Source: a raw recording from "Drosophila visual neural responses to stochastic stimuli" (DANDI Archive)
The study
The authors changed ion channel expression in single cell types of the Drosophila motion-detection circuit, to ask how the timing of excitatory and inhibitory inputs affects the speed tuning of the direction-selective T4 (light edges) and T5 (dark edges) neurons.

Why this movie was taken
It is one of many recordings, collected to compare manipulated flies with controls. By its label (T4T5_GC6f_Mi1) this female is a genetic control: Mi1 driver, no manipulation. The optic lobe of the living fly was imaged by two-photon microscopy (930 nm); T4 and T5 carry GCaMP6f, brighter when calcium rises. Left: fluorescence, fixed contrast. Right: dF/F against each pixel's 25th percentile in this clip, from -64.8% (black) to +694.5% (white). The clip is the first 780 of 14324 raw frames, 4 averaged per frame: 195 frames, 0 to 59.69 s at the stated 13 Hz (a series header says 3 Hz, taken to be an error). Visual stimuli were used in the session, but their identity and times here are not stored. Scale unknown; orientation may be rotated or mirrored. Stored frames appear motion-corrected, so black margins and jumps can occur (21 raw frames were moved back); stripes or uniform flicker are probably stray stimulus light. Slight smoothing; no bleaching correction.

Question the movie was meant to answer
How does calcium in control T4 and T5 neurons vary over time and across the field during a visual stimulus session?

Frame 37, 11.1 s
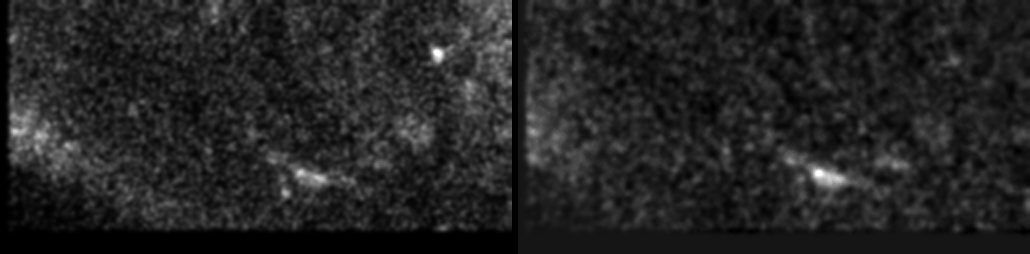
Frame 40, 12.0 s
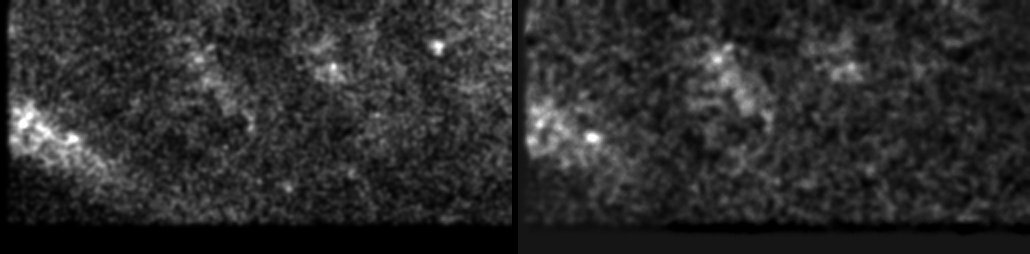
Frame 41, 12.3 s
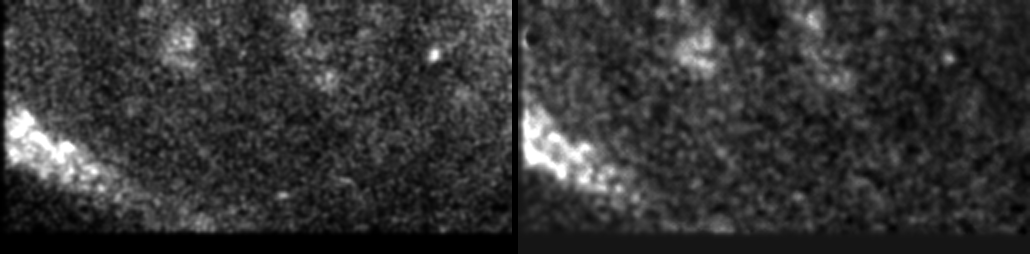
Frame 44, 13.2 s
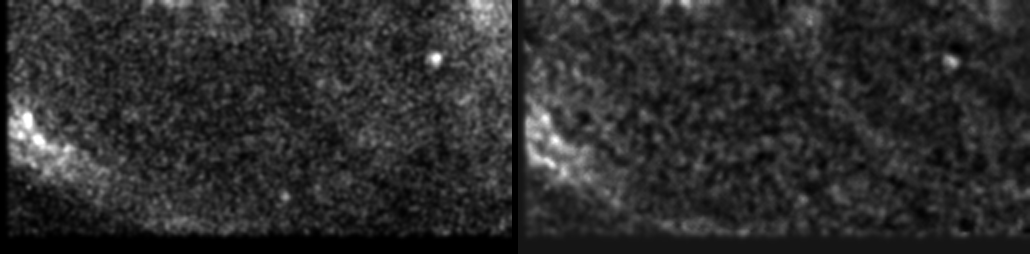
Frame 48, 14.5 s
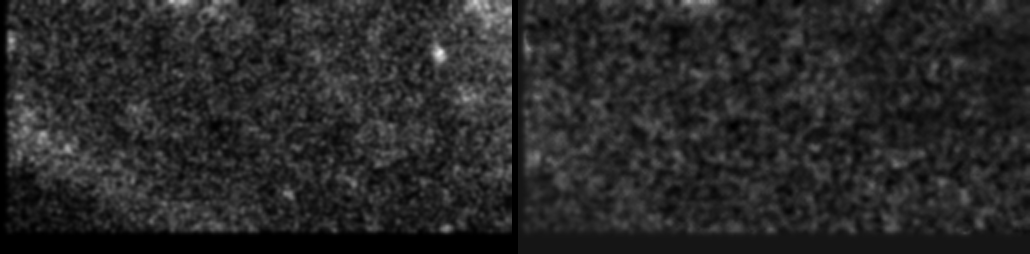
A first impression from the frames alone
Latencies to the two sweep directions add up to about 5 s at every site, as if one edge crosses the same screen both ways at one speed. Seen: after the first onset responses (8.6 and 32.3 s), lower interior sites are active about 2.5 s later in both cycles. Upper-limit sites are active about 4.0 s later in cycle 1 and about 1.2 s later in cycle 2. The sums are about 5.0 and 5.2 s. The falling-glow sweeps (23.4 to 24.6 and 45.5 to 46.8 s) give about the same sums if each starts 12 s after the onset before it. Established: retinotopic motion detectors fire when an edge reaches their receptive fields. Inference: one edge crosses in about 5 s, in alternating directions, at 12 s intervals, and the recorded columns view an off-centre part of the screen. This recovers much of the missing stimulus from the neurons alone. It also explains why the band followed the onset after more than 2 s in one cycle and about 1 s in the next.

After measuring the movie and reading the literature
Opposite edge sweeps give mirror-image response times
In fly motion-detecting neurons, places that light up early when activity sweeps one way light up correspondingly late when it sweeps back, and for light sweeps the two times add up to nearly the same value in four of the five flies where this could be measured, as expected if one edge crossed the same screen in both directions at one speed.

What could not be tested comes first: there is no stimulus log, the excerpt holds one trial of each sweep, and the source paper could not be read. The edge itself is inferred. One of the five flies with enough data, 958, does not follow the rule (9 of 59 blocks).

T4 and T5 neurons each watch a small patch of the world and signal when an edge moves through it, T4 for light and T5 for dark edges. Their terminals keep the order of the patches, so a crossing edge should appear as a travelling strip of activity. The movie shows four: up the image at 11-13 and 23-25 s, down it at 33-35 and 45-47 s. Background light rises with the first and third and falls with the second and fourth, which suggests light, dark, light reversed, dark reversed.

The reader claimed that the times in the two directions add to a constant at every site. They do at most: 14 of 16 shared blocks for light and 11 of 11 for dark are within 0.5 s of one sum. By rows the light sum is 46.09 s (SD 0.10) although the first sweep alone spans 1.54 s; the dark sum is 70.32 s (SD 0.08). Two light blocks are outliers, the right-hand chain is noisier, and the spread between rows and pixels slightly exceeds one frame, the reader's own limit. The '5 s' is 5.2-5.4 s with the reader's anchors and about 6.1 s with glow onsets, including two response delays.

Within one fly a constant sum merely restates that equal, opposite waves cross one map. Between flies it says more. All six share the schedule. For light, fly 134 is about 2 s earlier one way and 2 s later the other; over six flies the slope is -0.85, r -0.99. Without fly 134 it falls to -0.63 to -0.79. Light sums repeat in 3 of 4 testable other flies (18/18, 23/23, 25/33; 958 fails). Dark sums repeat in 1 of 2, and their cross-fly relation is weak. Stray light in fly 263 ramps over 5.9-6.9 s on the same schedule.

Processing is an unlikely cause: averaging limits timing to 0.3 s, glow was subtracted, and quiet windows give almost no events.

The explanation, one screen crossed both ways at about one speed, is likely but unconfirmed. It recovers a stimulus rather than new biology, and locating T4/T5 receptive fields from edge timing is published practice (PMC8769539).

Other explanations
1. Processing artefact (glow, motion correction, averaging): about 3%. A near-uniform glow was subtracted, sweeps are local and reverse, and quiet windows give 0-3 blocks in any fly. Averaging 4 frames limits timing to 0.308 s but cannot create a reversal; the per-pixel dF/F scaling was not used, only the left panel. Frame shifts at 27-29 s lie outside the windows. The 60 s excerpt gives one trial per sweep.
2. Spontaneous waves: <1%; same schedule in six flies.
3. Two edges of different speed or path: about 8%. Row slopes of -0.87 to -0.89 allow a modest speed difference or screen distortion; in 958 it is not excluded.
4. The constant sum is a restatement: largely true. Any equal and opposite waves over one map give a constant sum; only the cross-fly trade-off adds to it, and that relies heavily on fly 134.
5. Exactly 5.0 s: not established; depends on anchor and two response delays.
6. 958 as a failed measurement rather than a counterexample: plausible, its responses are prolonged and messy, but not tested.

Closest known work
Nearest, opened: PMC8769539, Sci Adv 2022: GCaMP6f in T4/T5 terminals, ON and OFF edges in eight directions; terminals picked by edge responses; receptive-field centres found by back-propagating response times after a 9.6 degree delay correction. Same principle: response time in several directions encodes position. What is left here: the stimulus was unknown and its timing is recovered from the responses. That is an application, not a new phenomenon.
PMC5047565 (opened): topographic T4/T5 maps to gratings; no latencies in the passages read.
PMC12488493 (opened): T4 retinotopy, H2 responses to moving edges; no latency sums in the passages read.
PMC13211874 (opened): C2/C3 effects on T4/T5; no sum rule in the passages read.
PMC5582866 (not opened): T4/T5 direction tuning.

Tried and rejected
A first cross-movie pass (spatial band-pass, 7 s windows) gave pixel r -0.10 for light and 0.01 for dark in the main movie; onset transients and prolonged responses are the likely cause, since transient-only peaks restored the relation even with 7 s windows (16/21, 11/13). In a check other flies gave light r -0.34 to -0.85 and dark r from -0.44 to 0.89. Dark sums at shared blocks in 958: no relation (p 0.68). Raising the threshold leaves only 4 light and 3 dark blocks in the main movie. Glow-ramp fits outside 263 scatter from 0.6 to 10.2 s and dark-corner timing scatters too; neither used as evidence. A glow-onset calculation crashed and was not used. Row windows in a check were chosen after seeing the kymograph.

